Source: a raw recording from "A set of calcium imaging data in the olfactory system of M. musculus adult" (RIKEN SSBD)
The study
Two-photon GCaMP imaging in living adult mice of sensory neurons, their axon terminals in olfactory bulb glomeruli, and mitral/tufted cells, comparing activity during nasal airflow and during odors at several dilutions.

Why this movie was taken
It is one of many such recordings, not chosen for what it shows, so it may be uneventful. It films olfactory bulb mitral/tufted cells (dendrites in glomeruli, inferred), with valeraldehyde 1:10000 and continuous nasal airflow instead of sniff pulses (both inferred from file labels); a periodic-airflow recording is its counterpart. GCaMP (variant not recorded) brightens when calcium rises. Both panels show the same 509 x 24 µm strip. Top: gray fluorescence, fixed contrast, lightly smoothed. Bottom: dF/F against the mean of 41-46 s, blurred by 4 µm: black no change, red +30%, yellow +80%, white +150% or more, blue -25%, cyan -50%. Detector offset is not subtracted, and motion and bleaching are not corrected. Frames are 0.106 s apart, each the mean of 3 scans, from 41.0 to 60.8 s of a 315 s recording. Stimulus times are not recorded; first odor onset, of six presentations, is inferred at about 48 s, and the odor may be pulsed.

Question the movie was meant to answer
Does fluorescence change along the strip before or after the inferred odor onset under continuous airflow, and if so where, when and in which direction?

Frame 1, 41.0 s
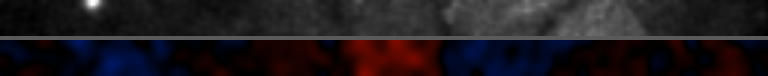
Mitral and tufted cells, the output neurons of the olfactory bulb, each send an apical dendrite into a glomerulus, where axons of sensory neurons sharing one odorant receptor release glutamate onto its tuft. Periglomerular and short-axon cells inhibit both the axon terminals and the tufts, so a glomerulus can be excited or suppressed. Calcium enters active dendrites through voltage-gated channels and NMDA receptors, and GCaMP reports it, slower than the spikes themselves. In rats, odor-free nasal airflow alone can impose its rhythm on mitral/tufted cells, probably through mechanically sensitive sensory neurons [PMC3027679]; steady flow removes the sniff rhythm that normally packages this input. The experiment asks how valeraldehyde, an aldehyde at 1:10000, changes output activity on that background.

Now, about 7 s before the inferred odor onset, the strip shows uneven resting fluorescence: two brighter, adjoining patches are probably glomerular tufts, the dimmer tissue weakly labelled neuropil, and the small intense spot an unidentified labelled structure. Calcium is apparently not uniform in time even without odor: a dim domain beside the bright patches sits about 10% above its own 41-46 s mean, while the first bright patch lies slightly below its mean. This may be ongoing, glomerulus-sized activity, but one frame cannot separate it from tissue movement or noise.

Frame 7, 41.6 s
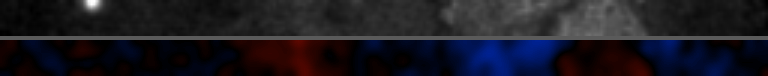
Separate glomerulus-sized territories appear to be fluctuating on their own, about 6 s before the inferred odor onset. The dim domain that began about 10% above its mean loses that excess within about 0.2 s and then sits slightly below it, as expected if a brief calcium rise in the tufts was ending; a decay this quick needs a fast GCaMP. By 41.5-41.6 s the second bright patch is 2-3% up, barely above frame noise though within its own borders, while its bright neighbour drops to roughly 10% below its mean and part of the dim tissue farther away brightens by about 5%.

Changes confined to whole territories and differing in sign fit independent spontaneous or airflow-driven input better than pixel noise or bleaching. Local inhibition could contribute, but the neighbour's sharpest drop occurs in a single frame, perhaps too fast for calcium clearance, so focal movement or scan-to-scan noise remains possible. No strip-wide response is present.

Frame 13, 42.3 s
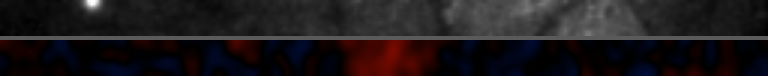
A new calcium rise begins in the dim domain beside the first bright patch, the same one that was elevated at 41.0 s. It sits near its mean until 42.2 s, then rises to about 8% above it within one frame, across a glomerulus-sized width of about 60 µm with fairly distinct borders. This probably reflects synchronous bursting of the tufts in one glomerulus. In other work, external tufted cells burst rhythmically in slices without odor [PMC5776129], and gap junctions and shared glutamate are thought to synchronize tufts within a glomerulus. Airflow-driven input is an equally plausible trigger.

Elsewhere, activity relaxes. The farther dim domain loses its rise soon after 41.6 s, and the second bright patch's small excess fades by 42.3 s. The first bright patch recovers unevenly toward its mean over about 0.7 s, making single-frame noise less likely for its dip. The dip need not mean inhibition: the baseline averages over ongoing fluctuations, so a lull between bursts would also read as negative.

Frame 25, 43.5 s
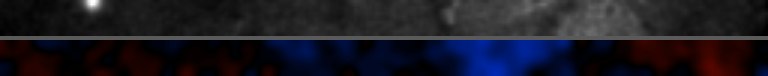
The first bright patch, probably one glomerulus's tufts, goes through a small, brief calcium rise and then a deeper, longer trough, still without inferred odor. It climbs to about 8% above its mean by 42.7 s, is back near it at 42.9 s, falls about 8% below by 43.1 s and, after a slight partial recovery, reaches about 13% below at 43.5 s. Its bright neighbour dips by 5-7% around 42.7-42.8 s and then returns toward its mean, so the two territories are not driven together.

The dim domain's burst fades over about 0.4 s as the first patch rises. That order could suggest spread between glomeruli, but one sequence cannot distinguish it from independent bursting. The trough fits a lull after a burst, though local periglomerular inhibition could deepen it. Because it lasts several frames and the patch's edges stay in place, single-frame noise and sideways movement are less likely; axial movement remains possible. The tissue beyond the second patch is about 4% up at 43.4-43.5 s, too weakly and briefly to interpret.

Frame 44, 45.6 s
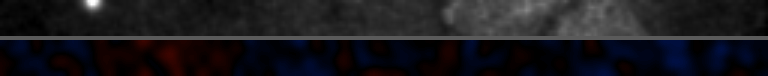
The first bright patch, probably one glomerulus's tufts, fires a stronger brief, synchronous calcium burst, still before the inferred odor onset. Its trough ends by 43.9 s, and fluorescence then stays within several percent of its mean until 44.7 s. At 44.9 s the whole patch stands about 17% above the mean, stopping at its border with the bright neighbour, which stays flat. By 45.2 s the excess is gone.

Two rises about 2 s apart, the first only half as large, with a trough between them, strengthen the reading of that trough as a lull, though inhibition is not excluded. Intrinsic external tufted bursting or airflow-driven input could trigger both. The neighbour's independence argues against whole-field movement.

The dim domain beside the patch is 2-3% up at 44.2-44.6 s and about 5% low during the burst, too weak to establish inhibition between glomeruli. By 45.6 s the strip is near its mean, apart from a faint rise in the dim tissue farthest from the bright tufts that is close to noise.

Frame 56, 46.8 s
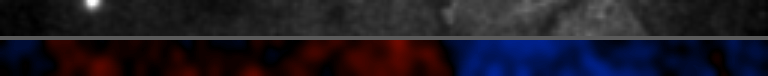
The first bright patch, probably one glomerulus's tufts, produces another short calcium rise and then drops below its mean, about 1 s before the inferred odor onset. It jumps to about 12% up at 45.7 s, decays by 46.1 s, rises weakly to 5% at 46.4 s, and is about 10% low at 46.8 s. With the burst only about 0.8 s after the previous one, the earlier 2 s spacing does not represent a steady rhythm, so irregular intrinsic bursting or fluctuating airflow drive fits better than a clock.

At 46.8 s the dim domain beside it is about 7% up, meeting the trough at their shared border. Lateral inhibition through short-axon and periglomerular cells could produce such opposition, but independent bursting is equally possible. The bright neighbour is also about 8% low and distant dim tissue is faintly raised. With a drop this fast, slight axial movement, dimming bright tufts and brightening dim surroundings, must be considered.

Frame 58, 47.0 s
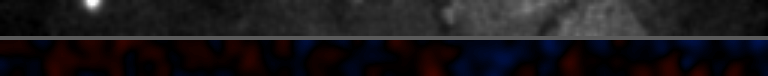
The opposition between the first bright patch and the dim domain breaks up within about 0.2 s, still roughly 1 s before the inferred odor onset. The three territories do not relax together. By 46.9 s the second bright patch is half way back to its mean and the dim domain has lost most of its excess, yet the first patch stays about 12% low up to its border with the dim domain. It recovers to within 2-3% of its mean only at 47.0 s.

This staggered return makes a single axial shift less likely to explain the whole pattern, although smaller local movement is not excluded. The quick upswing probably reflects renewed calcium entry as the tufts leave a lull. Local inhibition wearing off would look similar, but the patch staying low as the dim domain quiets neither proves nor excludes inhibition between them. Distant dim tissue is only faintly raised, close to noise, so no sustained or strip-wide response has begun.

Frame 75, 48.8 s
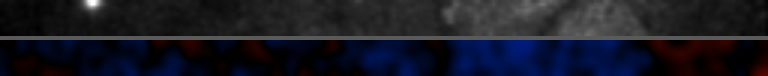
Around the inferred odor onset, the bright tufts do not burst; instead, both bright territories end up in a trough together. Until about 48 s they still alternate weakly: at 47.7 s the second patch is about 4% up while the first is 4-5% low, and at 48.0 s these signs reverse. A weak decrease then appears in the second patch and dim domain at 48.1-48.2 s and clears by 48.4 s. From 48.6 to 48.8 s both bright patches are low in every frame, the first deepening from 5% to 8% and the second steady at about 6%, with the dim domain 4-6% low.

A shared drop is what odor-recruited periglomerular and short-axon inhibition could produce, but a coincidental lull between bursts is equally plausible: the first patch was lower still about 2 s earlier. The tissue beyond the second patch is at or slightly above its mean by 48.8 s, so small axial movement also remains possible. No excitatory response to valeraldehyde is visible yet; suppression would need to persist to be convincing.

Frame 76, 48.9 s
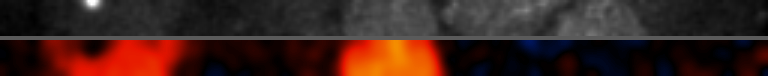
Two separate glomeruli now switch on together, about 0.9 s after the inferred odor onset, in what is probably the first excitatory response to valeraldehyde. Within one 0.1 s frame, the dim domain beside the first bright patch goes from slightly below its mean to nearly 50% above, across about 60 µm. A broader territory around the small intense spot reaches about 30%, while the spot itself hardly changes. Both rises exceed every earlier burst, and offset left in the signal makes them underestimates.

The tissue between them, about 100 µm wide, stays near its mean, which favours shared sensory input over local spread. Probably sensory neurons whose receptors bind valeraldehyde release glutamate onto these tufts, opening NMDA receptors and voltage-gated calcium channels; a coincident spontaneous burst is less likely.

The bright patches return to their means without bursting, so their trough lasted only about 0.3 s and gives little support for sustained odor-driven suppression. Their stability also argues against movement.

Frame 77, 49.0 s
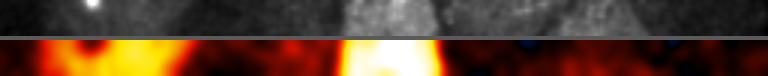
The mitral/tufted tufts of both recruited glomeruli are still taking in calcium, making a coincident spontaneous burst much less likely than a valeraldehyde response. Within one more 0.1 s frame, the domain beside the first bright patch climbs from nearly 50% to about 140% above its mean, 150% or more in its core, and the territory around the small spot from about 30% to 70-75%. Both grow mainly in amplitude, with nearly fixed borders, as expected if each glomerulus is driven by its own sensory axons. The stronger response probably reflects denser or better-matched receptor input, perhaps amplified by glutamate shared among tufts, though resting brightness also affects the ratio.

The first domain now outshines the bright patches, so its earlier dimness reflected low resting calcium at least partly, correcting my reading of weakly labelled neuropil. Between the two, a band bordering the stronger glomerulus rises about 15% and the rest about 5%, through weak recruitment or out-of-focus light. The first bright patch stays near baseline, but the second, on its far side, rises about 9% within its own borders, more than in any earlier frame. With the quiet patch lying between, scattered light cannot explain this; weak odor input or an airflow change at odor delivery could.

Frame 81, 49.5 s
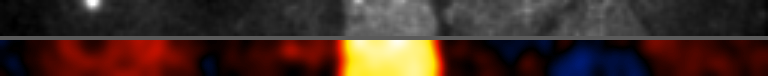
The valeraldehyde-recruited tufts are already losing calcium, so this first response is a brief transient even though airflow is continuous. The glomerulus around the small spot holds near 75% above its mean until 49.2 s, then falls to about 15% by 49.5 s. The stronger glomerulus peaks later, at roughly 180% at 49.2-49.3 s judged from the raw fluorescence, which is not clipped, and is still about 110% up at 49.5 s.

Their different time courses suggest that each glomerulus follows its own input. Stronger sensory drive or glutamate shared among tufts may prolong firing in one, while weaker drive ends sooner in the other. The decline probably means that glutamate release has dropped, through the end of an odor pulse or through periglomerular inhibition of axon terminals and tufts.

The second bright patch loses its roughly 9% rise by 49.3 s, together with the weaker glomerulus, and is about 5% below its mean at 49.5 s. It therefore seems to share the brief drive weakly; odor-recruited lateral inhibition could add the small dip, but earlier spontaneous troughs were as deep.

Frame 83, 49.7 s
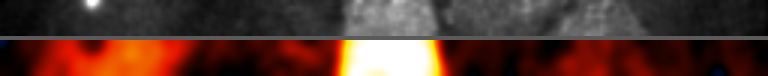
Both recruited glomeruli take in calcium again about 0.7 s after their first rise, so my reading of the response as a single brief transient was premature: the decline at 49.5 s was a partial trough between two waves. The stronger glomerulus turns up first, at 49.6 s, and is above 150% by 49.7 s. The weaker one stays near 15%, then jumps to about 40-45% in one frame, while the small spot within it changes much less.

This near-simultaneous return, with most of the tissue between them changing little, suggests a shared drive, probably a second odor pulse reaching the sensory neurons. A rhythm in airflow or network bursting is also possible. The stronger glomerulus starts its second wave from calcium not yet cleared, so the waves summate there.

The second bright patch rises again too, to about 12% at 49.7 s, beyond its odor-free range and in step with this wave as with the first. In the periodic-airflow recording of the same strip, this patch swings with every 0.6 s sniff, so it is probably airflow-sensitive and may be reporting a change of flow that accompanies the odor; weak odor input is the alternative. Either way it is briefly excited, which weakens the case for sustained lateral inhibition.

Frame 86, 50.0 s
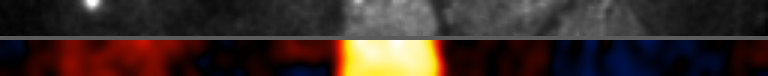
The second wave of calcium entry peaks and begins to fall, repeating the order of the first: the weakly driven glomerulus drops out early while the strongly driven one stays loaded. The tufts around the small spot reach about 50% above their mean at 49.8 s, then fall to about 13% by 50.0 s. The stronger glomerulus peaks at about 180% at 49.8 s and is still near 120% at 50.0 s.

This repeat fits pulsed drive shared by both, with firing or calcium outlasting it in the stronger one. The weaker glomerulus's second peak is below its first 75%. The stronger one regains its first level, but it started from about 110%, so it too adds less calcium the second time. Receptor adaptation, transmitter depletion, presynaptic inhibition of the sensory terminals or a weaker pulse could explain this; in the stronger one, indicator saturation could also compress the second rise.

The second bright patch falls with the wave, from about 12% up at 49.7 s to 3% below its mean at 50.0 s. That return follows its own brief rise, so it is no evidence for delayed lateral inhibition.

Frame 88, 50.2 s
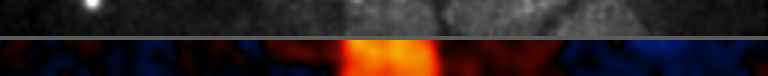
Calcium is now clearing from both recruited glomeruli, so the drive behind the second wave has probably largely stopped. The weaker glomerulus returns to its mean by 50.2 s, marginally below it, which is too little to call inhibition. The stronger one falls across its whole width, from about 120% to 75% at 50.1 s and just over 50% at 50.2 s. Halving in about 0.2 s suggests little new calcium entry, with the indicator's own decay setting part of that rate.

About 0.5-0.6 s after the second rise began, the stronger glomerulus is at about 75%, whereas it still stood near 110% at the same stage of the first. Its second wave reached the same peak from a higher start, but the drive was probably shorter as well as adding less calcium. Adaptation, presynaptic inhibition or a smaller odor pulse could explain this.

The second bright patch is only about 3% low, and the dim tissue beyond it about 5% low, so this slight dip is not confined to one glomerulus. The first patch, nearer the active glomerulus, is about 6% up, giving no sign of inhibition graded by distance.

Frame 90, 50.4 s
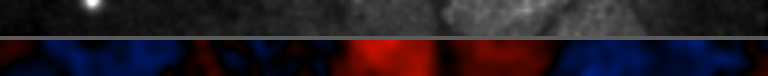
The strongly driven glomerulus keeps clearing calcium with no third wave so far: its tufts fall across their whole width from just over 50% above their mean to 30% and then about 17%. Each 0.1 s frame removes a similar fraction of what remains, giving a decay constant near 0.2 s. This smooth course suggests that firing has largely stopped and that calcium extrusion plus GCaMP unbinding set the pace.

The weaker glomerulus goes past its mean, and at 50.3-50.4 s the territory around the small spot is 5-6% low, several times its odor-free frame-to-frame variation. Periglomerular inhibition of axon terminals or tufts after the response could cause this undershoot, as could a pause in background input; it needs to persist to be convincing.

The first bright patch rises to about 9% as its active neighbour fades, within its spontaneous range but against its suppression. The second patch and tissue beyond are 4-6% low, no deeper than in odor-free troughs.

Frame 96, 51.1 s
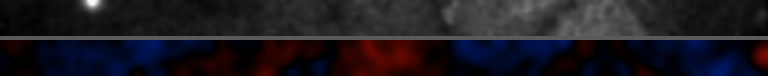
The strongly driven glomerulus stops clearing calcium at its earlier pace. Its tufts reach about 12% above their mean at 50.5 s, tick back up to about 17% at 50.6 s, then ease to 7% by 51.1 s, whereas a 0.2 s decay constant predicts only about 1% left. Some calcium entry therefore probably continues, through residual sensory glutamate or weak tuft firing, although slow calcium extrusion could add to such a tail. The small upturn, about 0.8 s after the second peak, could be a faint third wave, but it is close to noise and the weaker glomerulus does not share it.

The weaker glomerulus stays about 5% low on average for some 0.7 s, well outside its odor-free variation, so the undershoot is real. Inhibition after the response or reduced background input could both explain it.

The first bright patch drops from its 9% excess to about 10% low by 50.7 s and only partly recovers, while the second returns to its mean by about 50.8 s. This resembles their odor-free fluctuation, so the second patch's dip did not become sustained lateral inhibition.

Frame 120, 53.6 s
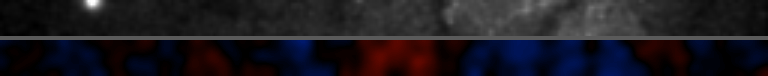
The first bright patch, one glomerulus not strongly recruited by the odor, fires another brief calcium burst at 52.1-52.2 s, about 15% above its mean and ending at its borders, as large as its odor-free bursts. Within about 0.4 s the strongly driven glomerulus, which had fallen to its mean by 51.5 s, rises to 10-12% at 52.5-52.6 s and fades to 2-3% by 52.9 s, with about 7% again at 53.6 s. This return after a full decay fits renewed weak firing, probably spontaneous or airflow-driven, better than a slow tail of calcium entry. As before odor, the order of the two bursts could suggest spread but does not show it.

The first patch then falls about 11% low at 52.9 s, as after earlier bursts, and the second is up to 10% low at 53.0 s; both are about 5% above their means at 53.3 s. Their shared low is therefore short and no sign of lasting suppression.

The weaker glomerulus remains about 3% low on average. The undershoot is shallower than at first but has not ended, while dim tissue beside it stays at its mean, so uniform bleaching does not explain it.

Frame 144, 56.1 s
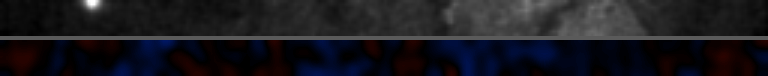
The glomeruli show weak, unsynchronised fluctuation. The first bright patch falls to about 8% below its mean at 54.0 s, then stands 6-7% above it at 54.4-54.6 s, which probably reflects another small spontaneous or airflow-driven burst. The tissue beyond the second patch is also 7% up at 54.4 s, while the second patch between them turns 8-9% low at 54.6-54.7 s. Such reversals argue against movement of the whole field or sustained odor-driven suppression of the first patch. It then fluctuates within several percent of its mean and is about 4% low at 56.1 s.

The strongly driven glomerulus falls to its mean by 54.0 s, rises about 6% at 54.6 s and is about 4% low at 55.7 s, consistent with brief weak firing rather than a slow calcium tail. The weaker one still averages about 2% below its mean, and the dim territory bordering the stronger one is 2-4% low as well. Single frames of this size are noise, but the averages are steady; reduced background input or lingering inhibition could cause them. Neither recruited glomerulus shows another large valeraldehyde-like wave.

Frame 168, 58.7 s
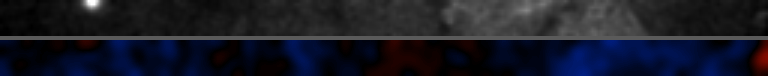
The first bright patch, probably one glomerulus not strongly recruited by the odor, fires another synchronous calcium burst about 10 s after the inferred odor onset. It dips about 8% at 57.6 s, stands about 15% up at 57.8 s and 12% at 57.9 s, within its own borders, and is back by 58.2 s. That size and brevity match its odor-free bursts, so its bursting machinery and background drive remain intact, further weakening any case for lasting odor-evoked inhibition there. Intrinsic external tufted bursting or airflow-driven input could be the trigger.

The second bright patch does not join. It is about 6% low at 56.6 s and again at 57.2-57.3 s, when the tissue beyond it is 6-9% low, and 8% low at 58.7 s together with that tissue, which had been slightly raised at 58.3 s. Around 58.7 s a small area at that end of the strip is about 8% up, peaking near 15%, perhaps the edge of another active glomerulus.

The strongly driven glomerulus fluctuates within a few percent of its mean and the weaker one stays about 3% low, with no further large response.

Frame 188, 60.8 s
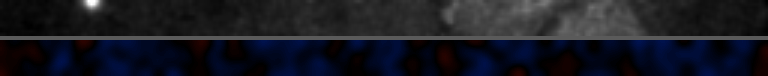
The tufts end the recording in weak, unsynchronised activity, with no further valeraldehyde-like wave. The strongly driven glomerulus rises only about 4% at 59.0 s and is back near its mean at once. The first bright patch is about 4% up at 59.3 s, 5-8% low at 59.7-59.9 s and 5-8% up again at 60.5-60.6 s, while its neighbour is 8-11% low from 60.3 to 60.6 s. By 60.8 s everything lies within a few percent of its mean.

The weaker glomerulus and the dim territory bordering the stronger one still average about 3% low, while the tissue between them is about 1% up and the small spot has not dimmed. Uniform bleaching would not spare those, so lower background drive, lingering inhibition or local focus change is more likely.

Probably intrinsic bursting and airflow-driven input sustain the fluctuations before and after odor. Against that background, the one large change under continuous airflow is the two-wave excitation of two glomeruli from 48.9 s, largely over by 50.4 s, with a smaller rise of the second bright patch in step with both waves. The only lasting decrease that follows the response directly is the weaker glomerulus's shallow low, whose cause the recording does not show.

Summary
Mitral and tufted cells extend dendritic tufts into glomeruli, where sensory axons excite them and periglomerular and short-axon cells inhibit them. GCaMP reports the resulting calcium. From 41.0 to about 48 s, before the inferred odor onset, glomerulus-sized territories fluctuated by roughly 5-18%, largely independently. The first bright patch was the most active, with bursts at 44.9 and 45.7 s. Intrinsic bursting or airflow-driven input probably sustained this.

At 48.9 s two separated territories, probably two glomeruli, switched on within one frame. The stronger reached about 180% by 49.2 s, the weaker about 75%. Calcium partly fell by 49.5 s, rose again at 49.6-49.7 s, and was clearing by 50.0-50.4 s. This probably reflects valeraldehyde-driven glutamate release onto both sets of tufts, perhaps in two pulses. The second bright patch rose 9-12% in step with both waves, beyond its usual range; the first bright patch stayed within its own. Afterwards only weak, unsynchronised activity was seen, including bursts of the first patch at 52.1 and 57.8 s resembling the odor-free ones, while the weaker glomerulus stayed slightly low.

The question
Yes: fluorescence changes both before and after the inferred onset. Before it, territories rise and fall by about 5-18% (41.0, 44.9, 46.8 s). After it, two territories brighten strongly: the one beside the first bright patch and the one around the small spot. Both rise from 48.9 s, dip, rise again by 49.7 s and are largely finished by 50.4 s. The second bright patch brightens slightly at 49.0-49.2 and 49.7-49.8 s. The weaker glomerulus then undershoots by 5-6% at 50.3-50.4 s and averages 2-3% low to the end; the bright patches show no convincing suppression.

In the periodic-airflow counterpart the same two territories brighten at nearly the same time, also in two waves. The second bright patch there swings between about 20% up and 30% down with each 0.6 s sniff, a rhythm absent here. The movie answers where, when and in which direction clearly, but attribution to valeraldehyde only partly: stimulus times are inferred, this is one presentation, and no odor-free trial was compared.

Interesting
1. The two recruited glomeruli rose together twice, 0.6-0.7 s apart, under both continuous and periodic airflow. The airflow-sensitive second patch shows no sniff rhythm here before odor, so residual rhythmic flow is unlikely, but it pulsed with both waves. A pulsed odor, a flow change during odor delivery or a network rhythm could cause this. The two waves are clear; their cause is uncertain. Record valve, airflow and respiration signals, and compare all six presentations with sensory-axon imaging.

2. Both glomeruli added less calcium in the second wave: the weaker peaked at 75% then 50%, and the stronger reached about 180% both times but started its second rise from about 110%. The periodic recording shows the same pattern. Receptor adaptation, presynaptic inhibition or a weaker second pulse could explain it, as could indicator saturation in the stronger. I am fairly sure of the difference in the weaker one. Use offset-corrected traces, a concentration series and GABA-B blockade.

3. The weaker glomerulus stayed slightly low after its response, and in the periodic recording it was also 2-4% low for several seconds before recovering. Dim tissue beside it did not fall, which argues against uniform bleaching. Inhibition or reduced background input could explain it; I am moderately sure it is real and unsure of the cause. By contrast, opposite changes in adjacent territories (46.8, 50.4 s) look like coincidence, because their traces are essentially uncorrelated in this segment. Average the six presentations after motion correction, then silence short-axon cells; naris closure would test background airflow drive.

